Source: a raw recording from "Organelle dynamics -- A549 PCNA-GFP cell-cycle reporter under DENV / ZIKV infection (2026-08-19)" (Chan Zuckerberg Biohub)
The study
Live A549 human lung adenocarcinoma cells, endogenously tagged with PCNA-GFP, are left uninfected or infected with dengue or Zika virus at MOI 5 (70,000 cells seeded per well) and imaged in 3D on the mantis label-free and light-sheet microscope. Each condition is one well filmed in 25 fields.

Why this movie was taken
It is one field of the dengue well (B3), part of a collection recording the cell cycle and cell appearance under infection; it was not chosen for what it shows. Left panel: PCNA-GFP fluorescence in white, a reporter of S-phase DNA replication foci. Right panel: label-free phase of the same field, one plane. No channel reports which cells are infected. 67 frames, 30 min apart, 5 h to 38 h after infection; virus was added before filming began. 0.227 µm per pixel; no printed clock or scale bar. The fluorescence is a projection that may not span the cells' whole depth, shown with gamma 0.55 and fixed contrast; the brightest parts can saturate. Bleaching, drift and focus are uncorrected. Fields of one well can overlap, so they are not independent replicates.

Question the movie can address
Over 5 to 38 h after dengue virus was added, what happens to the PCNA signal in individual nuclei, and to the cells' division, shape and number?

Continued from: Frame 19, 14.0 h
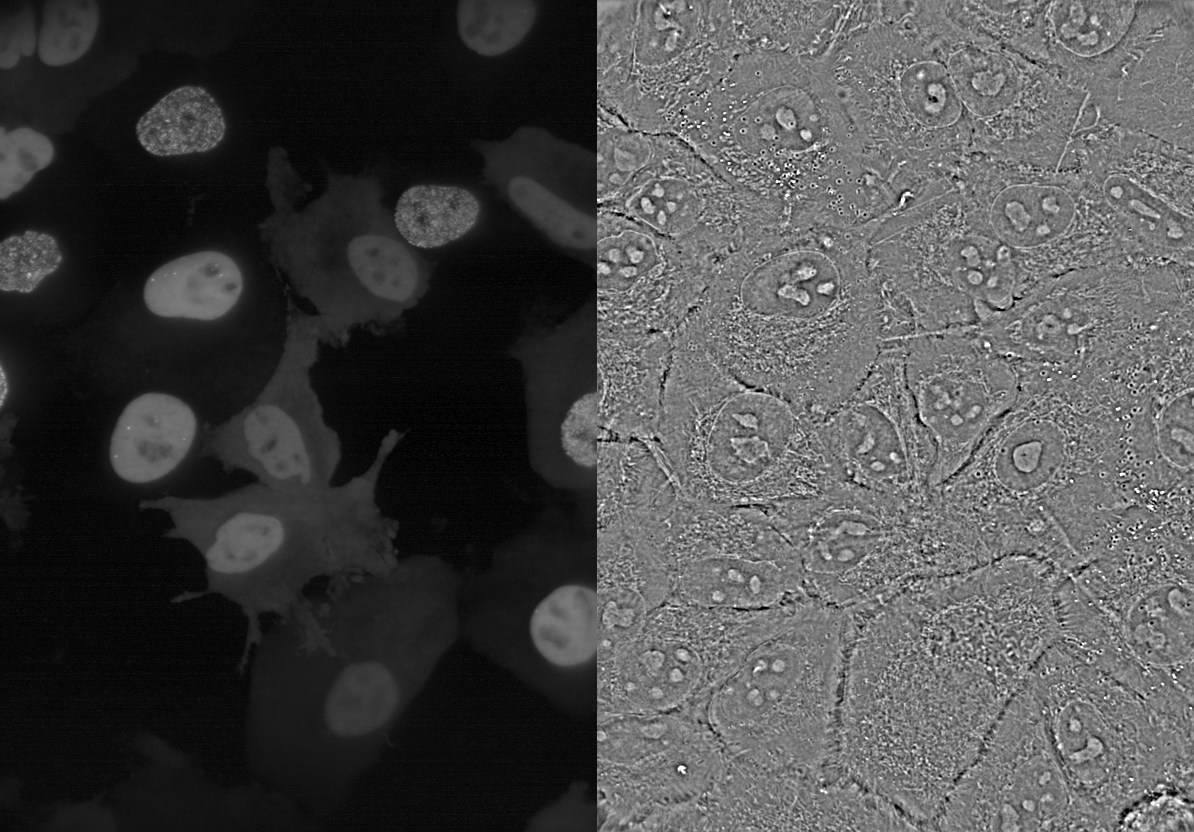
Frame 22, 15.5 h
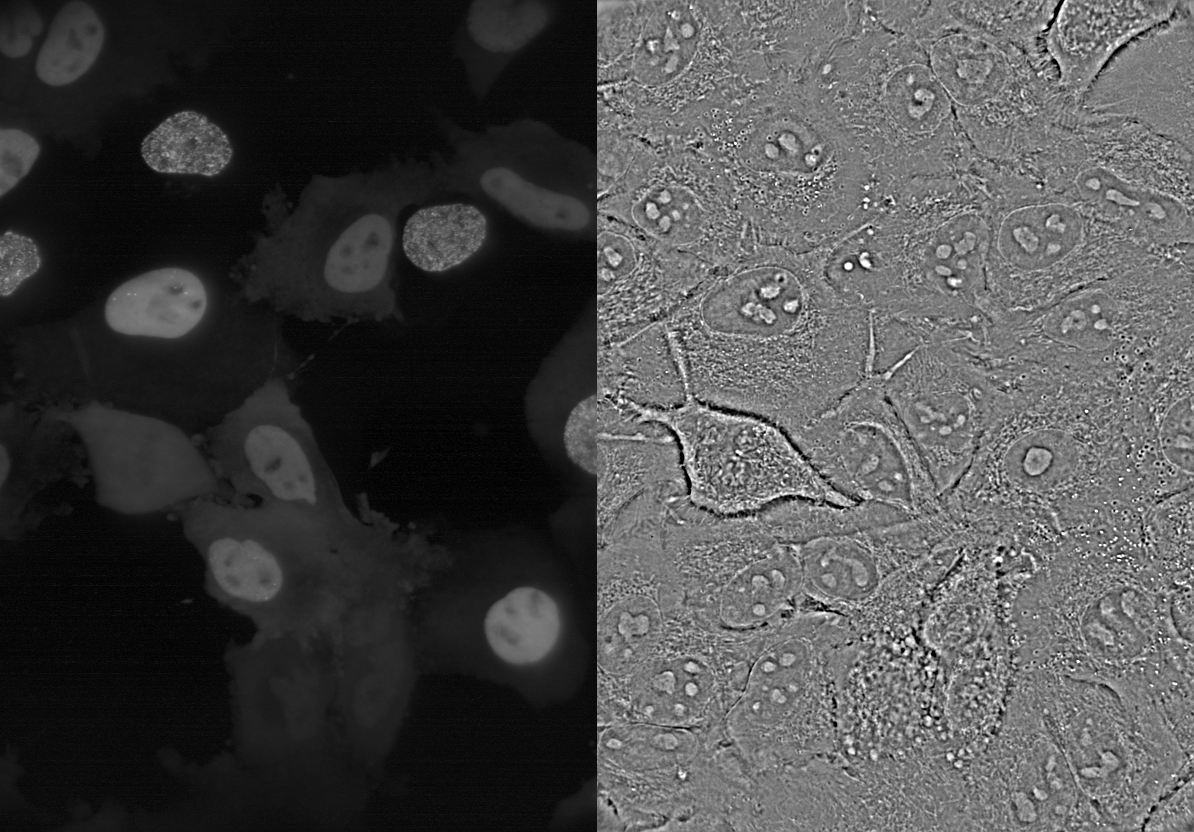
The suspected binucleate cell completes its mitotic entry and cleaves three ways. It is round by 14.5 h, when the lower nucleus has also lost its PCNA boundary, and splits by 15.0 h into three heavily blebbing lobes. By 15.5 h these are respreading, and PCNA is slightly enriched in irregular patches, so nuclei are already re-forming. Rounding rules out simple envelope rupture. Doubled centrosomes in a binucleate cell commonly build multipolar spindles, though I cannot see the spindle or confirm three separate daughters. Blebbing also occurs in apoptosis, but respreading favours mitotic exit.

Two more cells enter mitosis by 15.5 h. The left-central cell still has nuclear PCNA with tiny spots at 15.0 h, then retracts as PCNA fills it, indicating envelope breakdown. Those last spots therefore did not block mitosis, and my doubt about its G2 status was probably too strict. The upper-right corner cell retracts too, about 2 h after losing its foci: its nucleolar gaps and phase outline disappear, although PCNA still sits mostly in a rounded central region. The upper central nucleus keeps its spots and does not enter. Infection status remains unknown.

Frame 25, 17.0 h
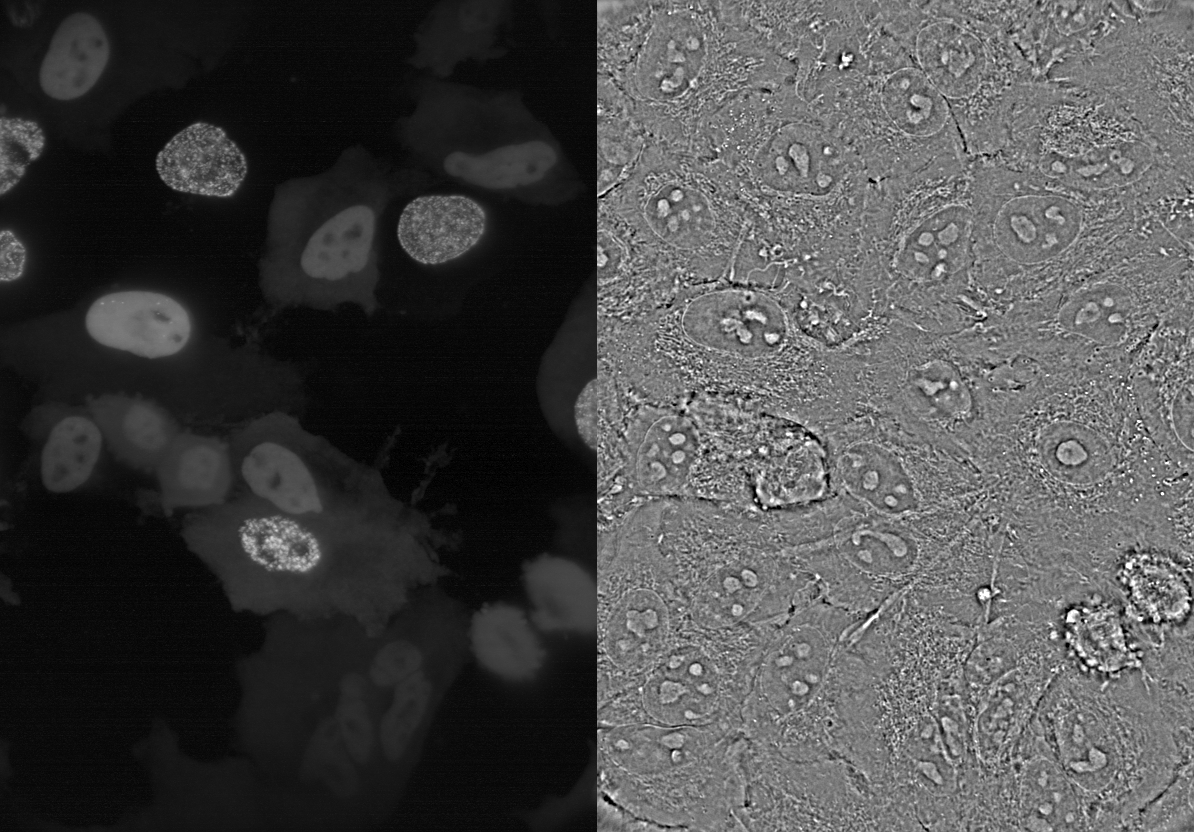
Cells keep moving through the cycle. The left-central cell rounds at 16.0 h and divides by 16.5 h, so entering mitosis with tiny PCNA spots did not prevent division; its daughters re-import PCNA by 17.0 h. The upper-right corner cell blebs at 16.0 h, and a respreading daughter re-forms a nucleus by 17.0 h. The lower-right cell holds even nuclear PCNA until 16.0 h, loses that compartment by 16.5 h and has two blebbing daughters by 17.0 h. It enters mitosis about 3 h after clearing its foci, a longer G2 than the first two cells.

The lower first-born daughter starts replicating at 15.5 to 16.0 h, about 7.5 h after its birth, while its sister stays even, so sister G1 lengths differ. Its first puncta become bright, coarse foci within 30 min. Uninfected nuclei of the same experiment also open S phase abruptly with coarse foci, so this need not signal stress. A left-edge nucleus also gains foci.

The three-lobed cell re-forms irregular, closely grouped nuclei within apparently continuous cytoplasm. That supports abnormal chromosome segregation but weakens my three-daughter reading, since cytokinesis may have failed. The upper central nucleus still retains spots without dividing.

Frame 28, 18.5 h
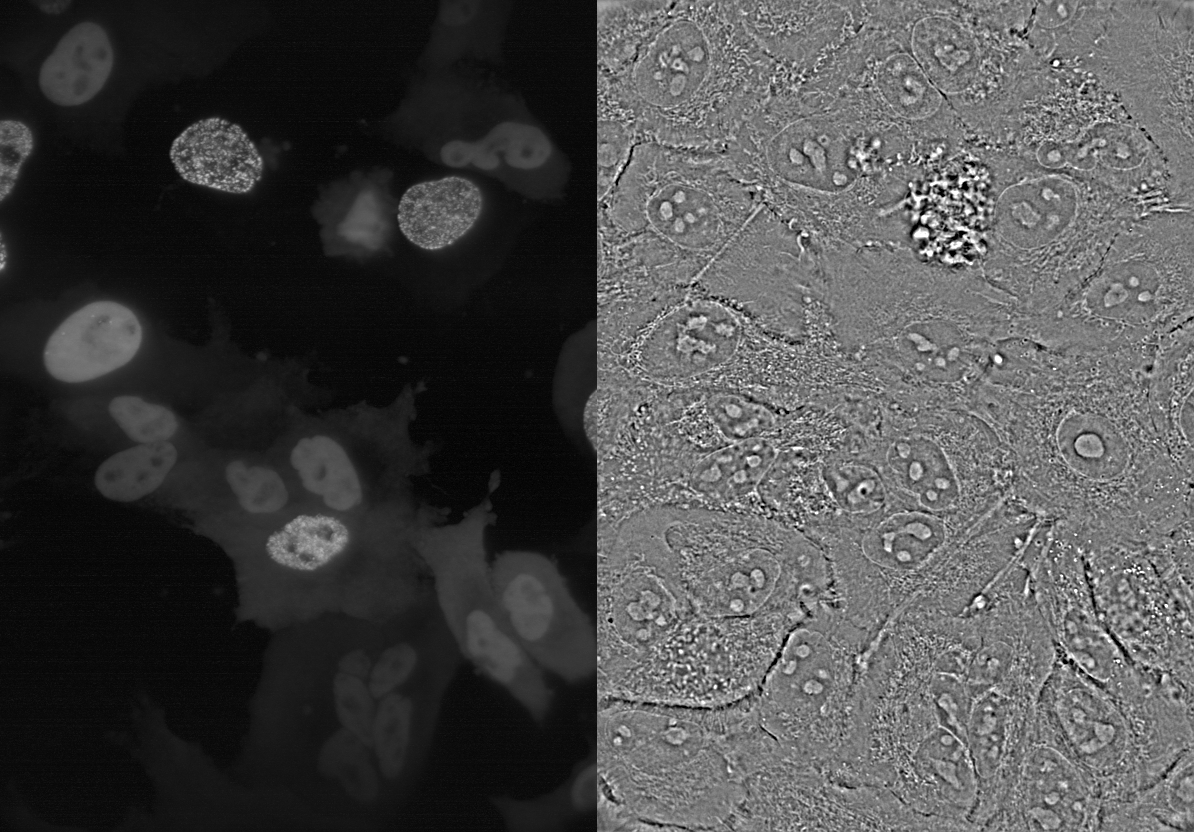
A cell beside the upper-right replicating nucleus probably begins to die, the first death evident here. It is one of the two daughters of the second mitosis, born at 10.0 h. Its even PCNA nucleus becomes deeply lobed by 18.0 h; by 18.5 h the cell has shrunk into a mass of coarse blebs, while PCNA stays concentrated in a collapsed, angular remnant. Mitosis would be expected to spread PCNA through the cell, so apoptosis is likelier. It showed no replication foci in the 8.5 h since its birth. Whether dengue caused this is unknown. Its sister's elongated nucleus, at the upper right, also becomes pinched into lobes, but that cell stays spread.

The lower-right daughters respread with nuclear PCNA by 17.5 h, so division there completes, and the left-central daughters sharpen their nuclei. The three-lobed cell now shows about four clustered nuclei in shared cytoplasm, strengthening the case for failed cytokinesis.

The first-born daughter's coarse foci become finer and denser, so its early coarse pattern probably did not mean late S. The bright nucleus with lingering spots still does not divide.

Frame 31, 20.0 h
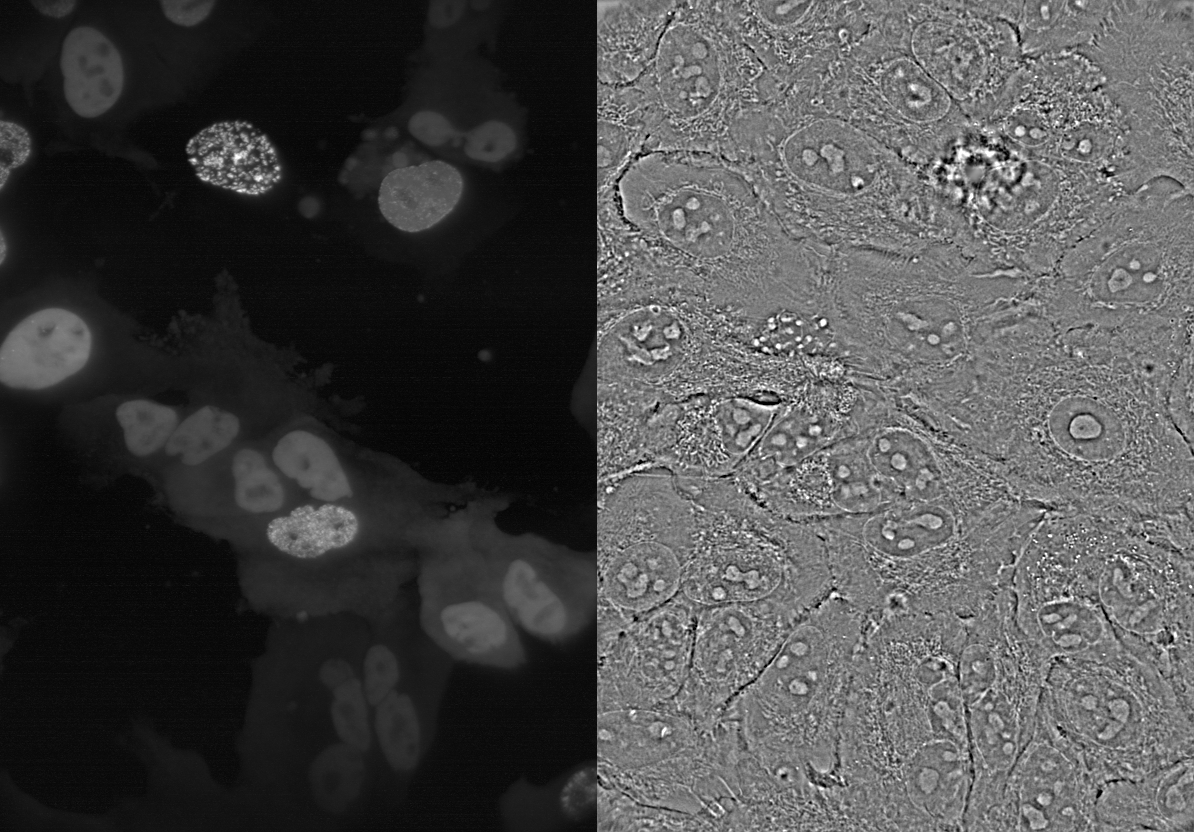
The upper-right replicating nucleus abruptly loses its replication foci. Its puncta are bright and dense at 18.5 h, weaker at 19.0 h, and by 19.5 to 20.0 h most PCNA is even, with only faint spots and re-emerging nucleolar gaps. Replication began there at 8.5 h, so bulk foci lasted about 10.5 h without the coarse late-S pattern that other nuclei pass through. Clamps have probably been unloaded early, by premature end or arrest of replication, rather than hidden by focus, because other S-phase nuclei keep sharp puncta. The loss coincides with the breakup of the dying cell beside it, whose PCNA disperses by 19.0 h into dim round fragments, probably apoptotic bodies; a link is only a guess.

The upper-left S-phase nucleus does coarsen normally: puncta merge into larger foci as its nucleoplasm darkens, so it advances toward late S. The first-born daughter keeps replicating about 4 h after its foci appeared.

A PCNA-dark cell at lower left retracts at 19.0 h; two neighbouring cells with clear nuclei occupy its place by 20.0 h, so it probably divided. The pinched upper-right nucleus narrows into two nearly separate lobes within one spread cell.

The bright nucleus with lingering spots remains undivided 9 h after losing its bulk foci, which suggests prolonged G2, perhaps checkpoint arrest.

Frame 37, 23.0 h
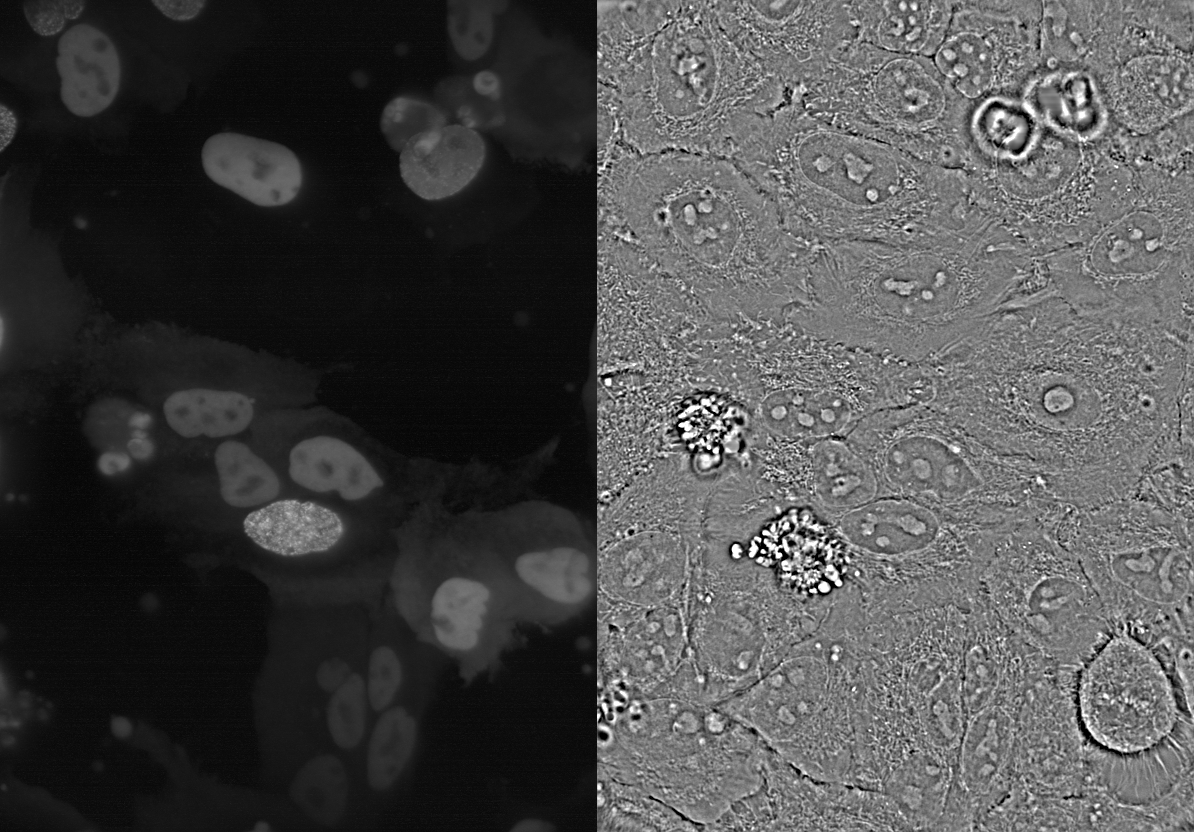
Cell death now outpaces division, with at least four more probable apoptoses in this interval. The upper-right cell with the pinched nucleus blebs, and its PCNA breaks up by 21.0 h, so both daughters of the second mitosis die. A left-edge cell collapses by 21.0 h; by its position it is the small migrating cell, still punctate at 20.5 h, about 15 h after it began replicating, so death can strike in S phase. A PCNA-dark cell near the centre-left also collapses into coarse blebs. The left daughter of the left-central pair blebs by 22.0 h while its PCNA nucleus is still whole, then fragments by 22.5 h, about 6 h after its birth; its sister, next to the first-born daughters, and an older neighbour that has slipped between the pair stay intact. The clustering fits infection-induced apoptosis, but infection status is unknown.

The upper-left nucleus coarsens its foci until 21.0 h, loses most by 21.5 h and the last by 22.5 h, about 16 h after its S phase began, and probably enters G2. The first-born daughter keeps fine puncta after 7 h. The upper-right nucleus stays almost even, so its focus loss at 19 to 20 h was lasting. A PCNA-dark lower-right cell rounds smoothly on retraction fibres by 23.0 h, suggesting mitosis rather than blebbing death.

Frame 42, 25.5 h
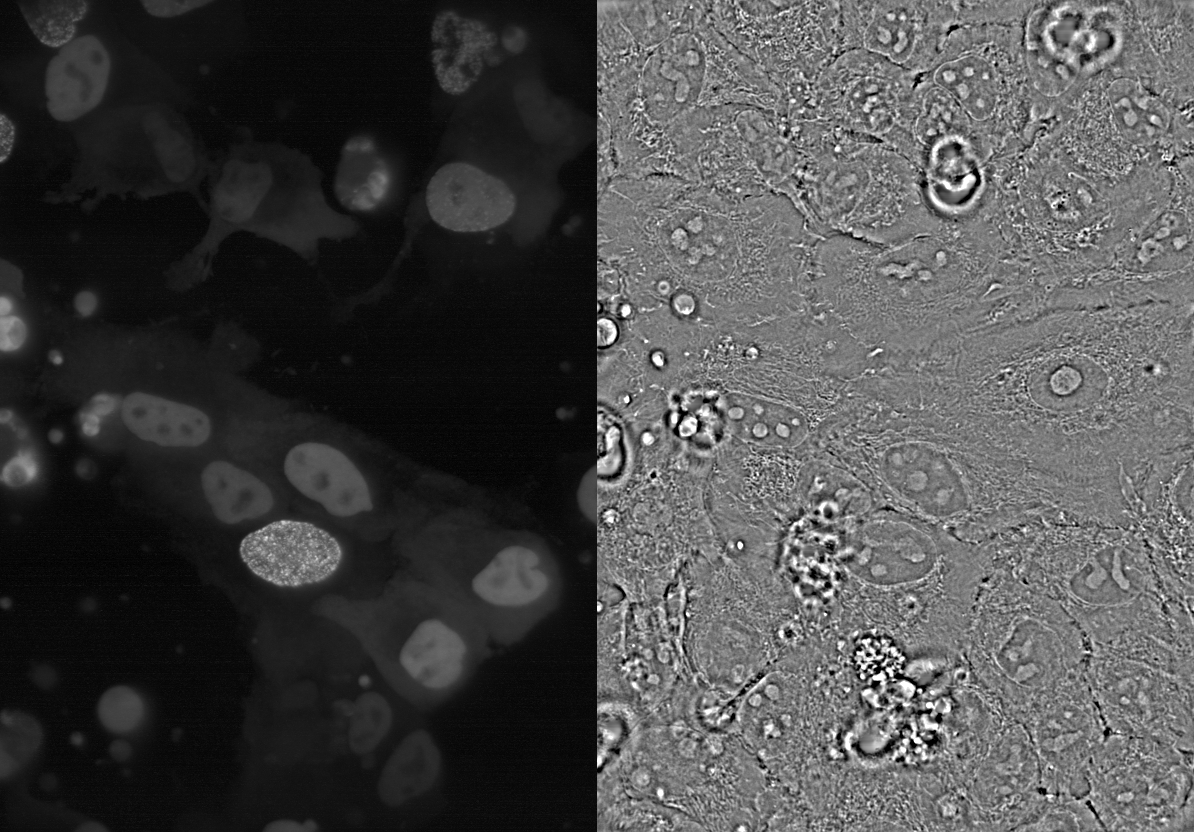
Division and death continue side by side. The bright upper nucleus, the one that cleared its last foci by 22.5 h, loses its nucleolar gaps at 23.5 h. By 24.0 h PCNA fills a bilobed, blebbing cell; two respreading daughters show dim nuclear PCNA by 25.5 h. Its G2 was again short, so S phase to division still works nearly 24 h after dengue was added. Its S phase, from 6.0 to about 22 h, matches the 16 to 20 h of two uninfected nuclei in the same experiment. The PCNA-dark lower-right cell flattens without debris by 23.5 h, consistent with division.

Within 30 min of 23.0 h, part of the clustered-nuclei group collapses into coarse blebs, probably apoptosis. Its left nuclei vanish by 24.0 h, but two right-hand nuclei persist, so my single shared-cytoplasm reading was probably wrong: some membrane separated them. Missegregation or infection could explain the death. At the left edge, where the nucleus with lingering spots left view, PCNA-bright fragments gather by 25.5 h, so that cell probably died undivided.

The top-right nucleus goes from even PCNA to coarse foci by 24.0 h, another abrupt S-phase onset. The first-born daughter's puncta strengthen and its nucleus enlarges from about 200 to 270 µm² between 22.5 and 25.5 h, which argues against stalled replication.

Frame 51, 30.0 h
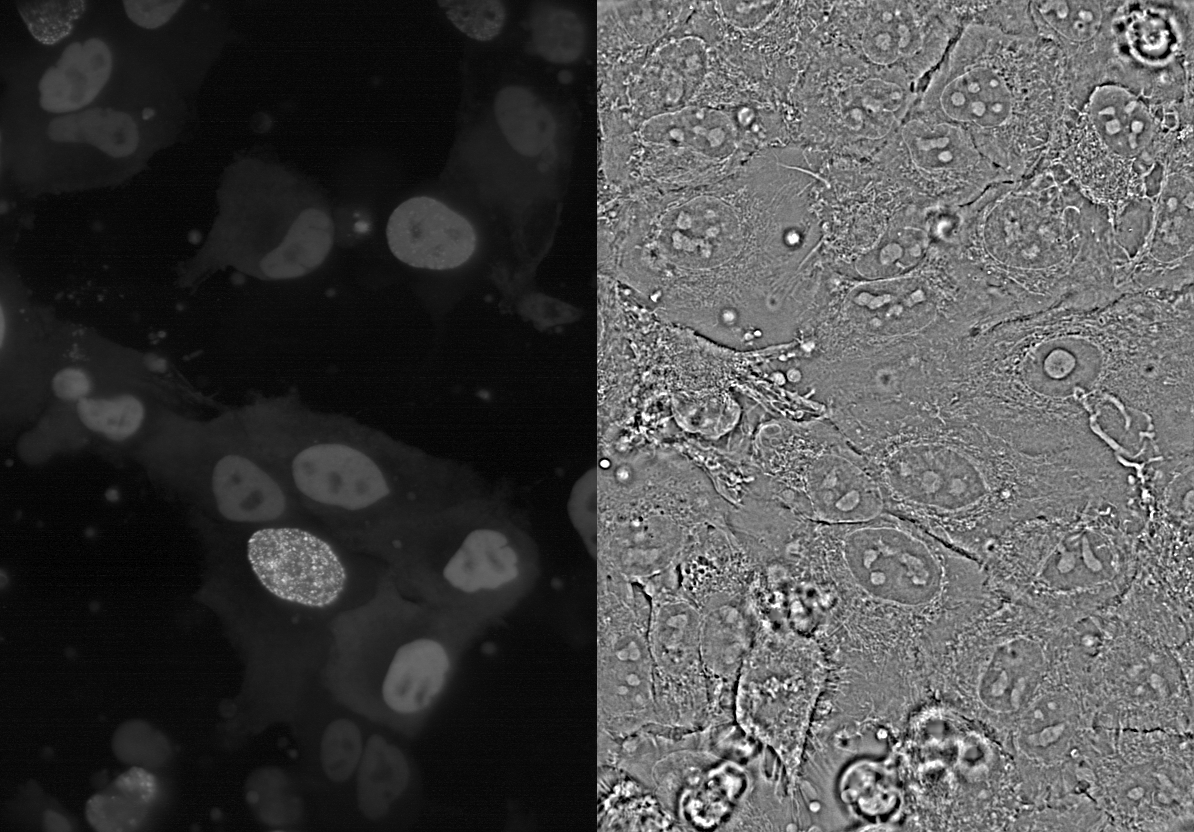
The first-born daughter is still replicating about 14 h after its foci appeared. Its puncta have resolved into brighter, more separate foci and its nucleus has grown to about 300 µm² by 30.0 h, so S phase is advancing. Two uninfected nuclei of this experiment took 16 to 20 h over S phase, so this is not yet slow for these cells. The upper-right nucleus is different: its PCNA stays almost even, with only faint residual spots, as it has been since about 20 h, so it is no longer in bulk replication and has not divided.

The daughters born around 24 h migrate apart and regain distinct nuclei without foci, so both are probably in G1. A PCNA-dark left-hand cell is round at 26.0 h, and paired nuclei near its place later suggest it divided. Another PCNA-dark cell, at the lower left, retracts at 30.0 h around a plate-like chromosome mass, so it is in mitosis.

The older neighbour of the left-central pair has a smooth nucleus until 28.0 h; it wrinkles by 28.5 h and is shrunken by 30.0 h, while its edge draws into ridges. The dead daughter's remains lie over it from 26 h, so compression is plausible, but early death is not excluded; nuclear PCNA is retained. Older PCNA-bright remnants break up and dim, probably as dead cells lyse.

